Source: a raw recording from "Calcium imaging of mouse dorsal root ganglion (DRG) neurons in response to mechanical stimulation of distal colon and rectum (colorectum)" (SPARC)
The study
The authors remove mouse colorectum with its spinal nerves and DRGs (T12 to S1), keep them in 32–34°C Krebs solution, and image whole ganglia while stimulating the colorectum mechanically (distension, mucosal shear) and then chemically, to characterise colorectal sensory neurons and map their positions.

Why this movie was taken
It is one of many routine recordings, not chosen for what it shows. S1 ganglion, female, 18.2 weeks, saline group (not explained further). VGLUT2 sensory neurons express GCaMP6f (brighter when calcium rises); widefield. Only a small share of a ganglion's neurons serve the colon. The stimulus, inferred from the file name, is probably graded distension (15 to 60 mmHg steps); onset times are not recorded. 175 frames, about 0–35 s (timed from this mouse's other recordings), one frame in 12 kept, so brief events can be missed. Scale unknown. Top: fluorescence as deposited, reduced in size. Bottom: same field, aligned, each spot's rise over baseline relative to its surroundings (black none, white 4%), lightly smoothed; it hides field-wide changes, and focus shifts, movement or drifting debris can light it up. Rings or crescents there when tissue shifts are probably dust on the optics.

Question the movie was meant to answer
Do any neurons in this ganglion change calcium during the recording and, if so, which, when and how?

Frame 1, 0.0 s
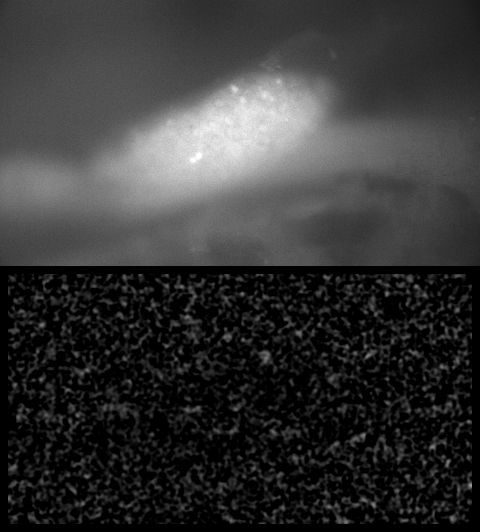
The S1 dorsal root ganglion lies as a spindle-shaped swelling along its nerve, packed with the cell bodies of sensory neurons. Each neuron sends one branch to the periphery and one toward the spinal cord. In colonic afferents, stretch of the gut wall is known to open mechanosensitive channels at the endings, and the resulting spikes travel in past the soma. When a spike invades the soma, voltage-gated calcium channels open and GCaMP6f brightens within a fraction of a second, then fades as calcium is pumped out or buffered. Distension, the probable stimulus, therefore asks which few of these neurons serve the colon, and at what pressure they fire.

For now the ganglion appears mostly quiet. Its VGLUT2 neurons glow steadily as a mosaic of small somata over a haze from deeper cells and axons. Two adjoining somata in the mid-ganglion and several near one edge are brightest, but brightness alone could reflect more GCaMP6f, a shallower position or high resting calcium, rather than firing. The change map is nearly all noise; one faint patch, over a bright soma in the edge group, could be slight calcium elevation or a small tissue shift, and needs later frames to decide.

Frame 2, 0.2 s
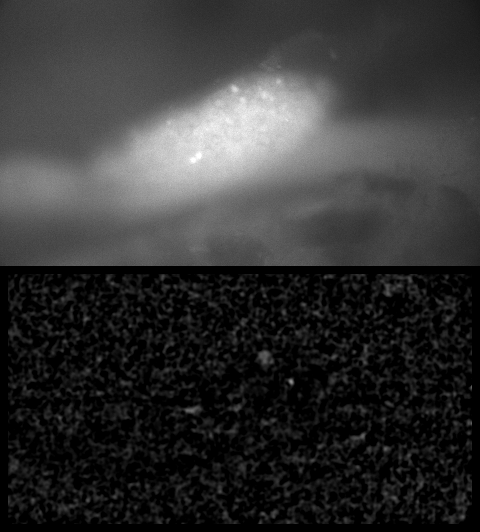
The ganglion remains largely at rest, but a small soma toward its right-hand end has probably just fired. A compact point there jumps by almost 3% within 0.2 s, as GCaMP6f does when a spike invades a soma and opens its calcium channels; in intact mouse DRG a single spike usually gives more than 3% (PMC6513768). The point is only slightly smaller than a typical soma, and the same spot lights up far more strongly in another recording of this ganglion, so a cell body is likelier than noise or dust. A decay in place over about a second would support this.

The faint patch over the bright soma in the edge group is still there, with little change in strength. Persistence makes chance noise less likely, but a patch already present at the start could be raised resting calcium or the tail of earlier firing. The tissue has not measurably moved, so displaced edges are a poor explanation for either signal. No distension onset is evident.

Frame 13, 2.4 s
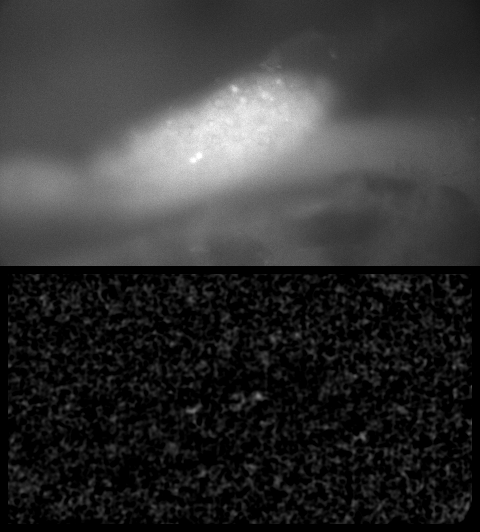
A few sensory neurons show weak, separate calcium signals while the ganglion as a whole stays at rest. The bright soma in the edge group stays raised, is clearest around 1.0–1.2 s at about 2%, then sinks almost into the noise by 2.4 s. Fading in place fits calcium clearance after a few spikes. The small point near the right-hand end decays over about a second, the course expected of GCaMP6f in these somata, where fluorescence recovers within 1–2 s of a spike (PMC6513768).

A broader spot near the ganglion's lower flank, toward the left-hand nerve, grows from about 1.0 s, reaches about 2% at 1.6–1.8 s and has nearly gone by 2.4 s, perhaps a neuron lying below the focal plane. Another soma, mid-ganglion, begins to rise at 2.0 s and is already near 2% at 2.4 s. The tissue stays still throughout, so movement explains none of these. Their staggered timing, without any sign that the gut has yet been stretched, suggests ongoing or spontaneous firing rather than a shared distension onset.

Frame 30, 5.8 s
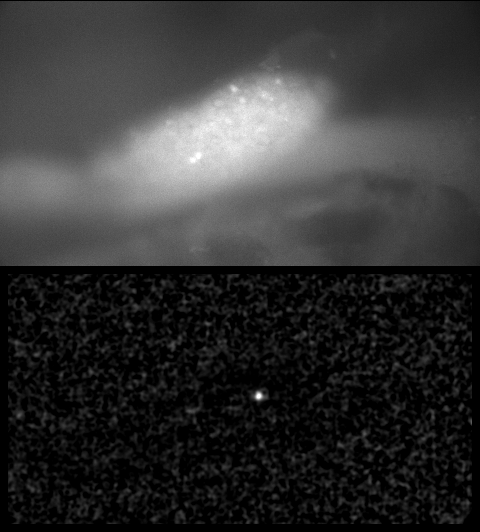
One sensory neuron in the mid-ganglion is now in a sustained calcium rise, the strongest response so far. Its spot climbs from 2.0 s to a peak near 5% at about 4–5 s, and is still about 4% above baseline at 5.8 s. It is compact, soma-sized and fixed in place while its neighbours stay at baseline, which argues against tissue movement or a focus change. The raw view barely shows it, since a rise of a few percent is lost in the haze from other cells.

A single GCaMP6f transient in these somata fades within 1–2 s (PMC6513768), so this neuron is probably firing repeatedly, with calcium entry offsetting clearance; the map clips near its peak. Distension is an unlikely trigger. The ganglion, still tethered to the colorectum by its nerve, lies motionless throughout the rise and begins to shift only at 5.6–5.8 s, more than three seconds later. Spontaneous or ongoing firing fits this order better.

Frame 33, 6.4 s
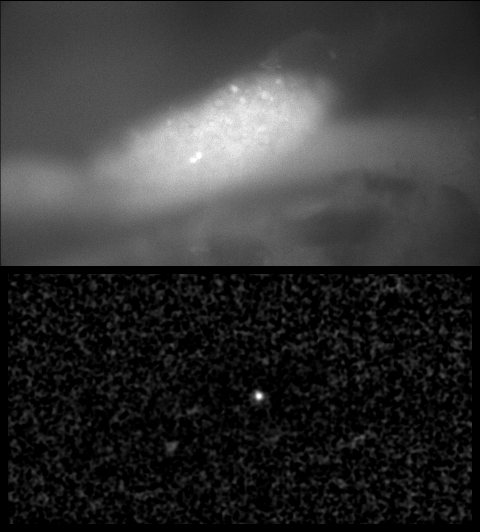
The colorectum has probably just been distended, and the active mid-ganglion neuron does not respond to it. Between 5.6 and 6.0 s the whole ganglion slides by roughly a fifth of a soma's width and stays there, as expected if the stretched gut pulls on the attached nerve. The neuron's calcium holds near 4% before, during and after this slide. Continued firing probably keeps calcium entry matched to clearance, but a discharge that began earlier and ignores the pull is unlikely to be driven by this step.

At 6.4 s a patch of nearly 2% appears on the ganglion's lower flank toward the left-hand nerve, in the same place as the spot of 1.6–1.8 s. The tissue has been still since 6.0 s, so movement is a poor explanation. A second neuron, probably lying deeper and so blurred, has more likely fired once or a few times, less than a second after the slide. As it also fired before the slide, this spike need not be a stretch response.

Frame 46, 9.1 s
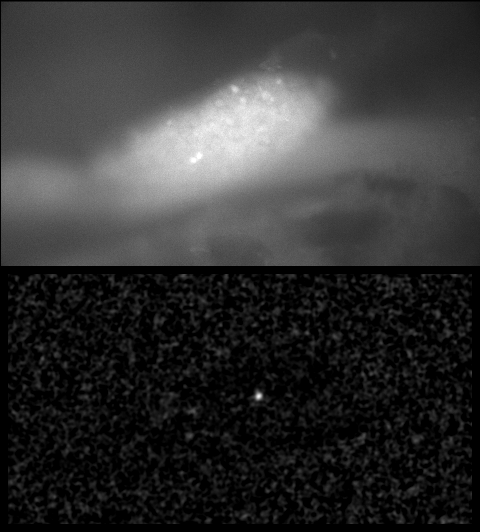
The mid-ganglion neuron's calcium begins to fall while the probable distension is still on. It holds near 4% until 8.0 s, then drops to about 3% by 8.9–9.1 s, with the ganglion steadily displaced. A decline this gradual is slower than GCaMP6f's own decay after a few spikes, so the neuron is probably still firing at a falling rate. Firing may instead have stopped: in DRG somata, mitochondria that took up a large calcium load can release it slowly and prolong the tail.

Two other cells also change. The lower-flank patch fades in place from 6.4 s to about 7.2 s, the course of a small calcium load being cleared. A soma next to the bright pair lights up at 8.9–9.1 s, by less than 2%. It lies more than a soma's width from the pair, so the pair's bright edges do not easily explain it, and one spike or a few would suffice. It was silent until now and fires about three seconds after the slide, as a neuron near threshold for this stretch might.

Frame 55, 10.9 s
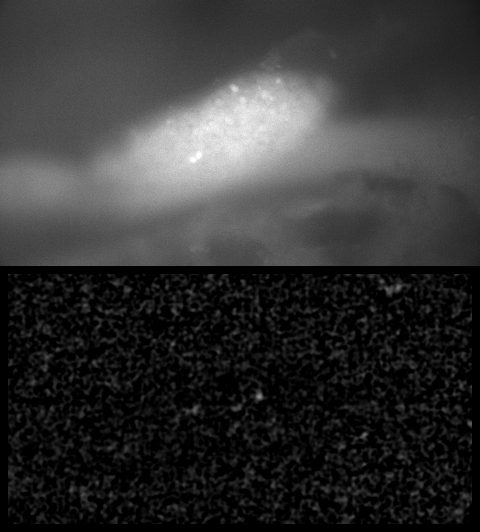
The active mid-ganglion neuron keeps losing calcium, at a pace that ignores the mechanical stimulus. Its signal slips from about 3.5% to 2% between 9.1 and 10.9 s, continuing a decline that began near 8 s. At 10.7 s the ganglion slides most of the way back, five seconds after it moved, which matches the five-second pressure steps used in this preparation (PMC6513768) and probably marks the end of the first step. The neuron neither drops nor pauses with this release. Its firing has probably slowed or stopped for its own reasons, with occasional spikes or slow release from mitochondria stretching out the tail.

The soma next to the bright pair clears its small calcium load by 9.3–9.5 s and stays silent, as expected after one spike or a few. At 10.9 s weak patches appear near the pair and between it and the active neuron, with others outside the ganglion. They come with the slide, so movement is their likelier source. No other neuron is recruited by the release.

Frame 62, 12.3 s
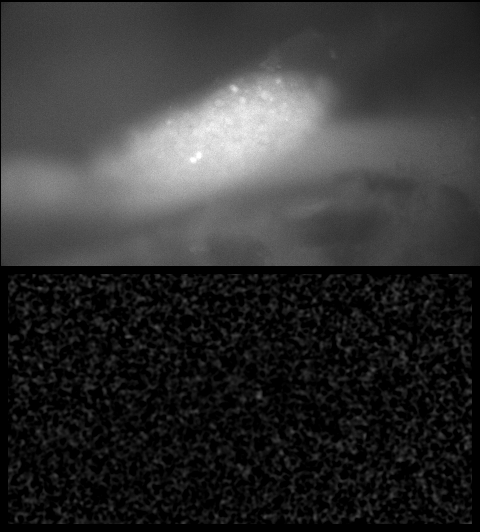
The mid-ganglion neuron has lost most of its calcium load, ending a response that has lasted roughly ten seconds. Its signal weakens in place from about 2% at 11.1 s to between 1% and 1.7% at 12.1–12.3 s, so a residue still stands above the noise. The small somata look crisper again at 12.3 s, yet the signal does not recover, so defocus contributed little and calcium really has fallen. Pumps and exchangers have probably cleared most of the load after firing stopped or became sparse. A decline spread over about four seconds fits a tapering discharge or slow mitochondrial release after a long train.

A second probable distension step is beginning. The ganglion lies still from 10.9 to 11.9 s, with all other neurons quiet, then slides again from 12.1 s, already further than in the first step by 12.3 s. No neuron has answered yet. The weak patches by the bright pair vanish with this slide, which supports movement over neuronal firing.

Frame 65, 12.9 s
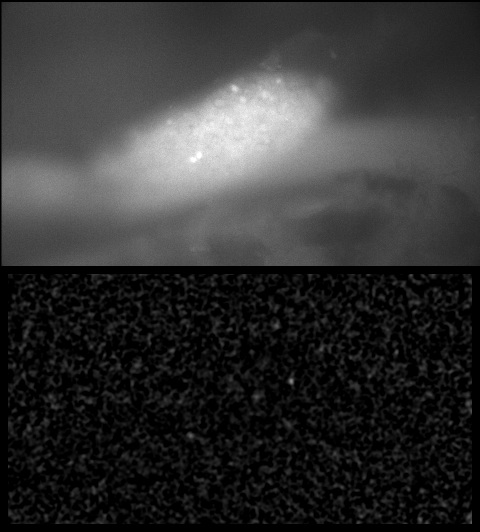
Two neurons fire together just after the second probable distension step begins. The ganglion completes its slide by 12.5 s, about a third of a soma's width from rest, and then holds still. At 12.7 s the soma next to the bright pair brightens by about 2%, and so does the small soma near the right-hand end, in the same place as its signal of 0.2 s. Both rise within about 0.2 s, fast enough for a spike or two invading the soma. They lie far apart in the ganglion and the tissue is no longer moving, so displaced edges are an unlikely cause. A shared stretch stimulus could explain their coincidence, although one event cannot exclude chance, and the small soma has also fired with the tissue at rest.

The soma by the pair already weakens at 12.9 s, while the small soma holds its level. The first mid-ganglion neuron only continues its slow loss toward baseline, with no new train. It therefore ignores a stretch that appears to reach other cells.

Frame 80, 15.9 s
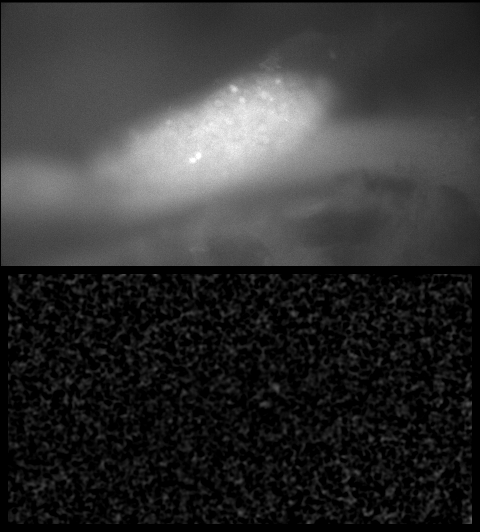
The soma next to the bright pair fires repeatedly during the second probable distension step, and a second mid-ganglion neuron joins more slowly. The soma by the pair gives separate calcium transients at 13.9 and 15.3 s, each a rise of about 3% within one frame that decays over 0.6–0.8 s. That is the size and shape of single-spike GCaMP6f signals in intact DRG (PMC6513768), so it is probably firing single spikes or very short bursts. The tissue stays still, displaced by the step, so movement does not explain them.

The second neuron lies close to the first, between it and the small soma near the right-hand end. It emerges by 13.1 s, about a second after the slide began, builds to about 1.5% by 15.1–15.7 s and eases slightly at 15.9 s. A slow, uneven climb suggests repeated spikes adding calcium before earlier loads are cleared, in a cell that lies deeper or expresses less GCaMP6f. The small soma decays over about a second. The first mid-ganglion neuron settles near rest.

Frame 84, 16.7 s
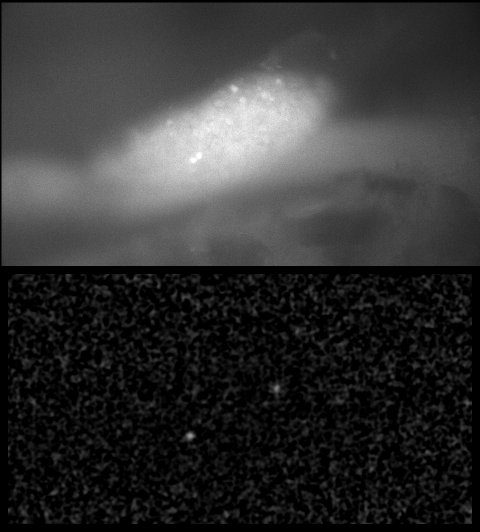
The soma next to the bright pair fires again, its fourth transient of this probable distension step. Its calcium starts up at 16.3 s, jumps to almost 4% at 16.5 s and is already falling at 16.7 s, the course of one spike or a very short burst. It has now fired roughly every 1.2–1.4 s since 12.7 s, a low steady rate. Colorectal afferents near threshold are known to give only a few spikes during seconds of stretch (PMC6513768), so this cell behaves as such an afferent might. The tissue is still, and the soma stands clear of the pair, so a displaced edge is not needed to explain it.

The second mid-ganglion neuron holds its calcium near 1% to 16.5 s, then strengthens to almost 2% at 16.7 s. It has not returned to baseline since 13.1 s, so a few new spikes probably add to a load still being cleared. Its smooth elevation beside its neighbour's discrete transients suggests different firing or calcium handling under the same stimulus.

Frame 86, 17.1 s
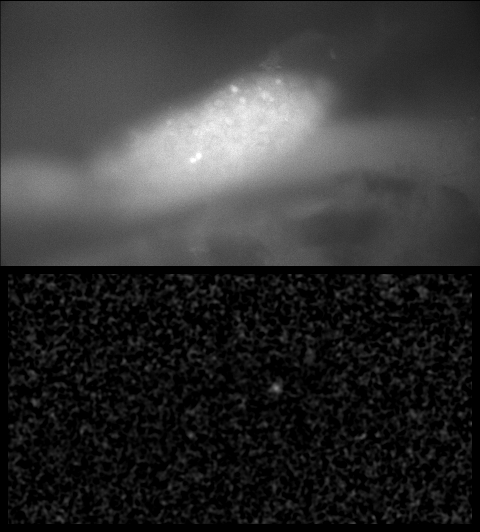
The second probable distension step has just ended, and the two active neurons do not follow it alike. Between 16.9 and 17.1 s the ganglion slides most of the way back, about five seconds after the step began. The soma next to the bright pair was already clearing its last transient: from 2.5% at 16.7 s it falls to between 1% and 2%, and no new spike refills it. Its decay began before the slide, so it reflects calcium clearance rather than movement.

The second mid-ganglion neuron keeps its calcium raised, at about 2% at 16.9 s and 1.5% at 17.1 s, with a fixed, soma-sized spot. It survives the slide almost unchanged, so movement is a weak explanation for its signal. Repeated spikes probably still balance entry against clearance, although with GCaMP6f taking 1–2 s to recover (PMC6513768) it is too early to say whether firing has stopped with the step. The signal remains well short of the first neuron's plateau, perhaps because this cell fires less or lies deeper under the haze.

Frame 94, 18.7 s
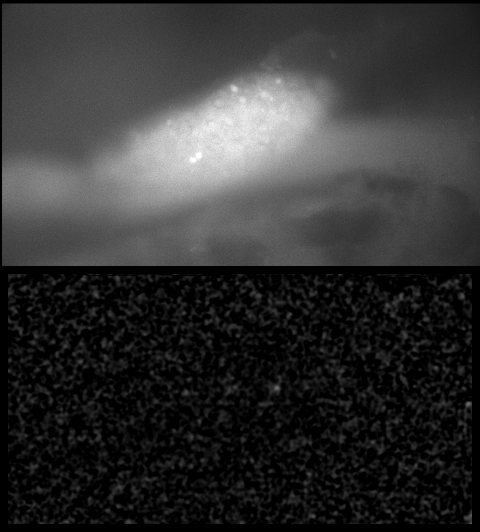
The second mid-ganglion neuron keeps most of its raised calcium through the pause between distension steps. Its spot is strongest around 17.3–17.5 s, near 2%, then sags to roughly 1–1.5% by 18.1–18.5 s without returning to baseline. The ganglion lies still over this time, near its starting position. Calcium that outlasts the release by more than a second fits continuing low-rate firing, or slow clearance after the longer load that began at 13.1 s. Either way, its firing is not simply switched off with the gut pressure.

The soma next to the bright pair behaves differently. It clears its last transient and stays silent from 17.3 to 18.7 s, as a stretch-driven afferent would once unloaded. At 18.7 s the ganglion slides again in a single frame, to about half a soma's width from rest and further than before. This probably begins a third, stronger distension step. The second neuron is about 1.5% at that moment, and the first mid-ganglion neuron remains quiet.

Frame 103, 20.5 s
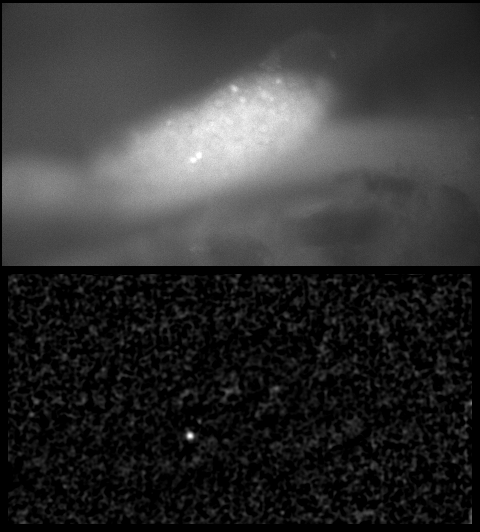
The soma next to the bright pair fires at once, and faster, in the third probable distension step. Its calcium jumps by about 3% at 18.9 s, within about 0.3 s of the slide, then to almost 5% at 19.3 s and again at 20.1 s, each rise completed within a frame or two. The second and later transients start before the previous load has cleared, so they ride on a raised floor of about 2–3%. Such summation is expected of GCaMP6f in these somata above about one spike per two seconds (PMC6513768). A shorter delay and higher rate than in the second step are what a mechanosensitive afferent should show if the pressure is higher. The tissue holds still after its slide and the soma stands apart from the pair, so movement cannot make this train.

The second mid-ganglion neuron also stays raised, reaching about 2% at 19.5 s and easing to 1–1.5% by 20.5 s. Its slower course within the same step suggests a different drive or calcium handling, not a common artefact.

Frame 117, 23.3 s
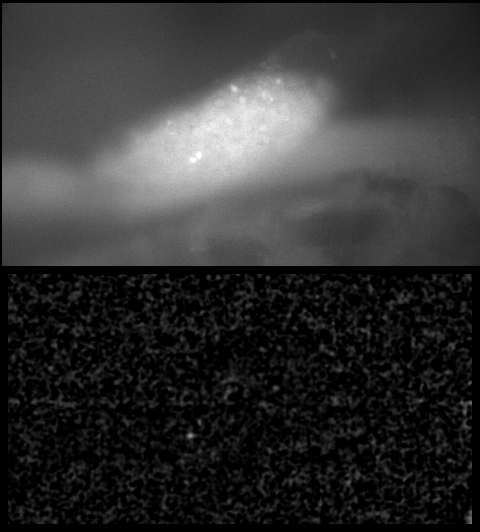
The soma next to the bright pair slows from a summating train to separate transients while the third probable distension step is still on. New rises peak at 20.7, 21.5 and 22.9 s, with the first near 6% and the last near 4%. Between them calcium falls to about 2.4% at 21.3 s, 1.5% at 22.5 s and 2.2% at 23.3 s. Each rise is fast and each fall takes under a second or so, as GCaMP6f follows when single spikes or short bursts are separated by pauses. Intervals lengthen from about 0.8 to 1.4 s under a maintained stretch, which fits an adapting afferent, though irregular firing could look similar.

The small arcs over the mid-ganglion are probably dust left behind by the displaced tissue. The displacement itself does not change over these seconds, so it cannot produce the rises and falls. The second mid-ganglion neuron also remains raised at a fairly even 1–1.5%, probably firing at a low rate. The first mid-ganglion neuron is silent, so the two active cells differ in drive or calcium handling.

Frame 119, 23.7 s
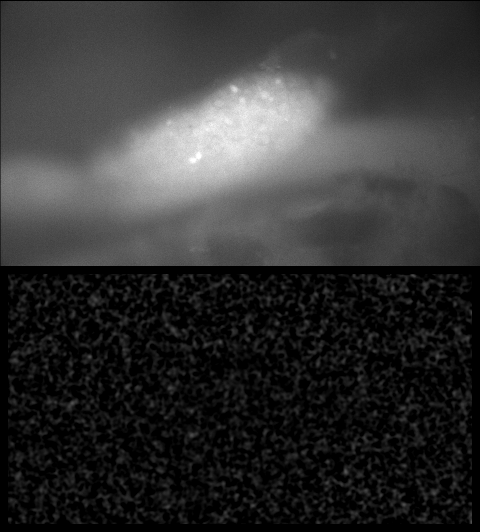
Both active neurons lose calcium as the third probable distension step ends. The soma next to the bright pair falls from about 2% at 23.3 s to 1% by 23.5–23.7 s, the tail of its last transient with no new spike to refill it. The second mid-ganglion neuron, raised throughout the step, falls from about 1.4% to 0.7% at 23.5 s and is almost at baseline by 23.7 s. A fall over a few tenths of a second is something GCaMP6f can follow when spikes stop and pumps, exchangers and buffers outpace entry.

The ganglion slides back only between 23.5 and 23.7 s, five seconds after the step began, and the dust arcs vanish with it. Both signals had already dropped by 23.5 s with the tissue still in place, so movement did not cause the main fall. Loss of drive as the gut is unloaded could explain both cells quieting together, more clearly than at the end of the second step, when the second neuron stayed raised. No other soma is active.

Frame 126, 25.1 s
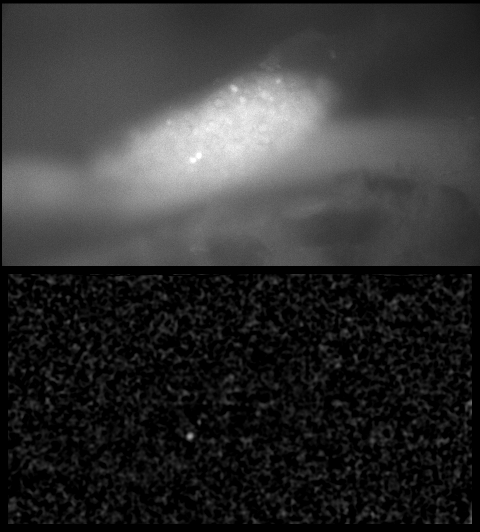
The soma next to the bright pair fires as a fourth probable distension step begins, after about a second of quiet. Its spot sinks to baseline by 24.3–24.7 s, shows only a hint at 24.9 s, and is compact and distinct by 25.1 s, a jump of about 3%. In the same frame the ganglion slides by about half a soma's width, as at the start of earlier steps. GCaMP6f can rise this fast when a spike or short burst opens voltage-gated calcium channels, and a stronger stretch could recruit an afferent almost without delay.

The coincidence needs some caution, since displaced bright edges can light up, and a tinier point at the pair itself probably does so. The new spot, however, has the same place, size and strength as this cell's transients when the tissue was still, which favours calcium. The two mid-ganglion neurons show no clear renewed rise. A weak, broad patch on the lower flank to the right of the pair, faint at 24.5–24.7 s before the slide, remains uncertain.

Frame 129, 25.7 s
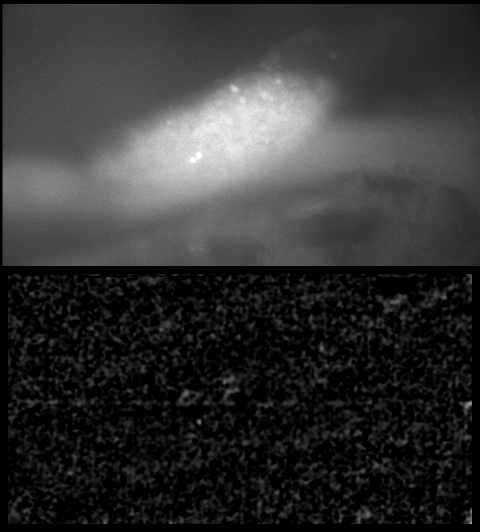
The soma next to the bright pair fires briefly at the onset of the fourth probable distension step and then pauses, although the stretch appears to continue. Its signal stays at about 3.5% at 25.3 s, drops to 1.5% at 25.5 s and nears the noise by 25.7 s. From the first hint at 24.9 s the event lasts under a second, as after a single spike or a few spikes, with no further firing to hold calcium up. The ganglion slides slightly further until 25.5 s and stays displaced, so the fall does not follow a release of the tissue.

Firing at the onset, then silence, suggests rapid adaptation of the ending or a brief dip in the local wall tension, though chance spacing of irregular spikes is possible. The step before drove a longer train at a smaller displacement, so this cell's output does not simply scale with stretch. The dust arcs strengthen by 25.3 s and remain at 25.7 s, after the soma has faded. The tinier point on the pair persists with them, as a displaced edge would. No other soma is convincingly recruited.

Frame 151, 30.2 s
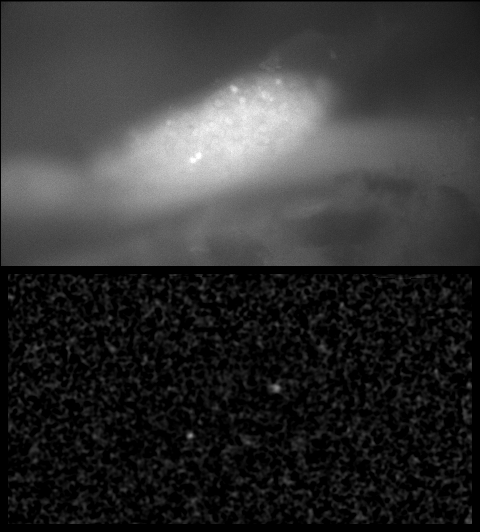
Several neurons are active in the second half of the fourth probable distension step. The soma next to the bright pair, silent from 25.9 to 26.8 s, gives three separate transients of about 3.5–4%, at 27.2, 28.2 and 29.8 s. Each decays over about a second before the next, so it is probably firing single spikes or short bursts at under one per second. The second mid-ganglion neuron fires again: near baseline through 28.6 s, it rises at 28.8–29.0 s, exceeds 2% by 29.6 s and is still that high at 30.2 s. Its spot sits exactly where it was before, so this is the same cell.

The small soma near the right-hand end brightens at 27.4 s and more strongly at 29.4–29.8 s, and a broad patch on the lower flank, perhaps a deeper neuron, is raised at 29.2–30.0 s. The tissue holds still until it slides back at 30.2 s, ending a five-second step, so movement explains none of these rises. The dust arcs vanish with the slide, as does most of the faint patch at the right end, which followed the tissue all along.

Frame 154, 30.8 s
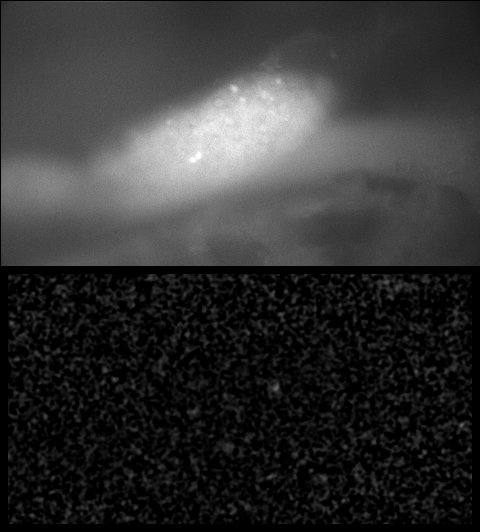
The active neurons lose calcium together after the fourth probable distension step ends, but at different rates. The soma next to the bright pair falls from about 2% at 30.2 s to 1% from 30.4 s, completing a decay that began at its 29.8 s peak. Spread over about a second, this is the normal recovery of a small GCaMP6f load in these somata (PMC6513768), with no new spike. The second mid-ganglion neuron drops from above 2% at 30.2 s to about 1.3% at 30.4–30.6 s and 1% at 30.8 s, still above the noise. Its firing has probably slowed, with clearance now exceeding entry.

The small soma near the right-hand end has returned to baseline by 30.6 s, and the broad patch on the lower flank has largely faded. The ganglion is back near its usual position by 30.4 s and lies still, so the later decline is not movement. Several cells quieting within a second of the release fits loss of a shared stretch drive, although most were already past their peaks when the tissue moved.

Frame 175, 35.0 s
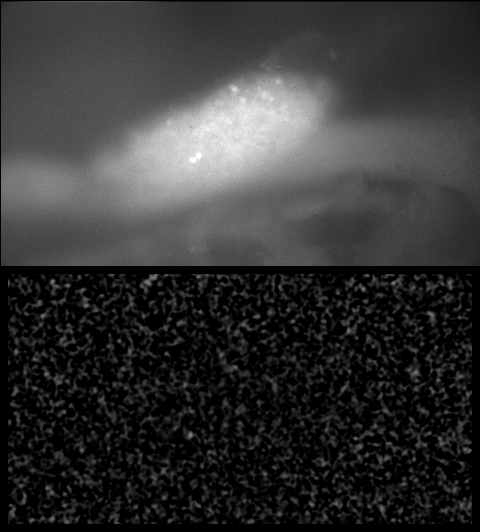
Two neurons go on firing after the last probable distension step, so their activity does not depend on stretch alone. The second mid-ganglion neuron holds its calcium at about 1–1.5% from 31 s, rises to 2.4% at 33.6 s, then sags to about 1% by 34.4–35.0 s without clearly reaching baseline. It probably keeps firing at a low, uneven rate, with a few added spikes at 33.6 s. Its fixed place and the still tissue argue against movement.

The soma next to the bright pair gives two more transients of about 3%, at 32.4 s and at 34.6–34.8 s, and is still decaying when the recording ends. Each rises within one frame and the first is nearly gone by 32.8 s, like the brief events during the steps. They are more widely spaced, about two seconds apart, as spontaneous firing or an afterdischarge from a gut wall still recovering might be. No other cell is recruited. The first mid-ganglion neuron stays silent to the end, and most of the ganglion's neurons have shown no detectable response.

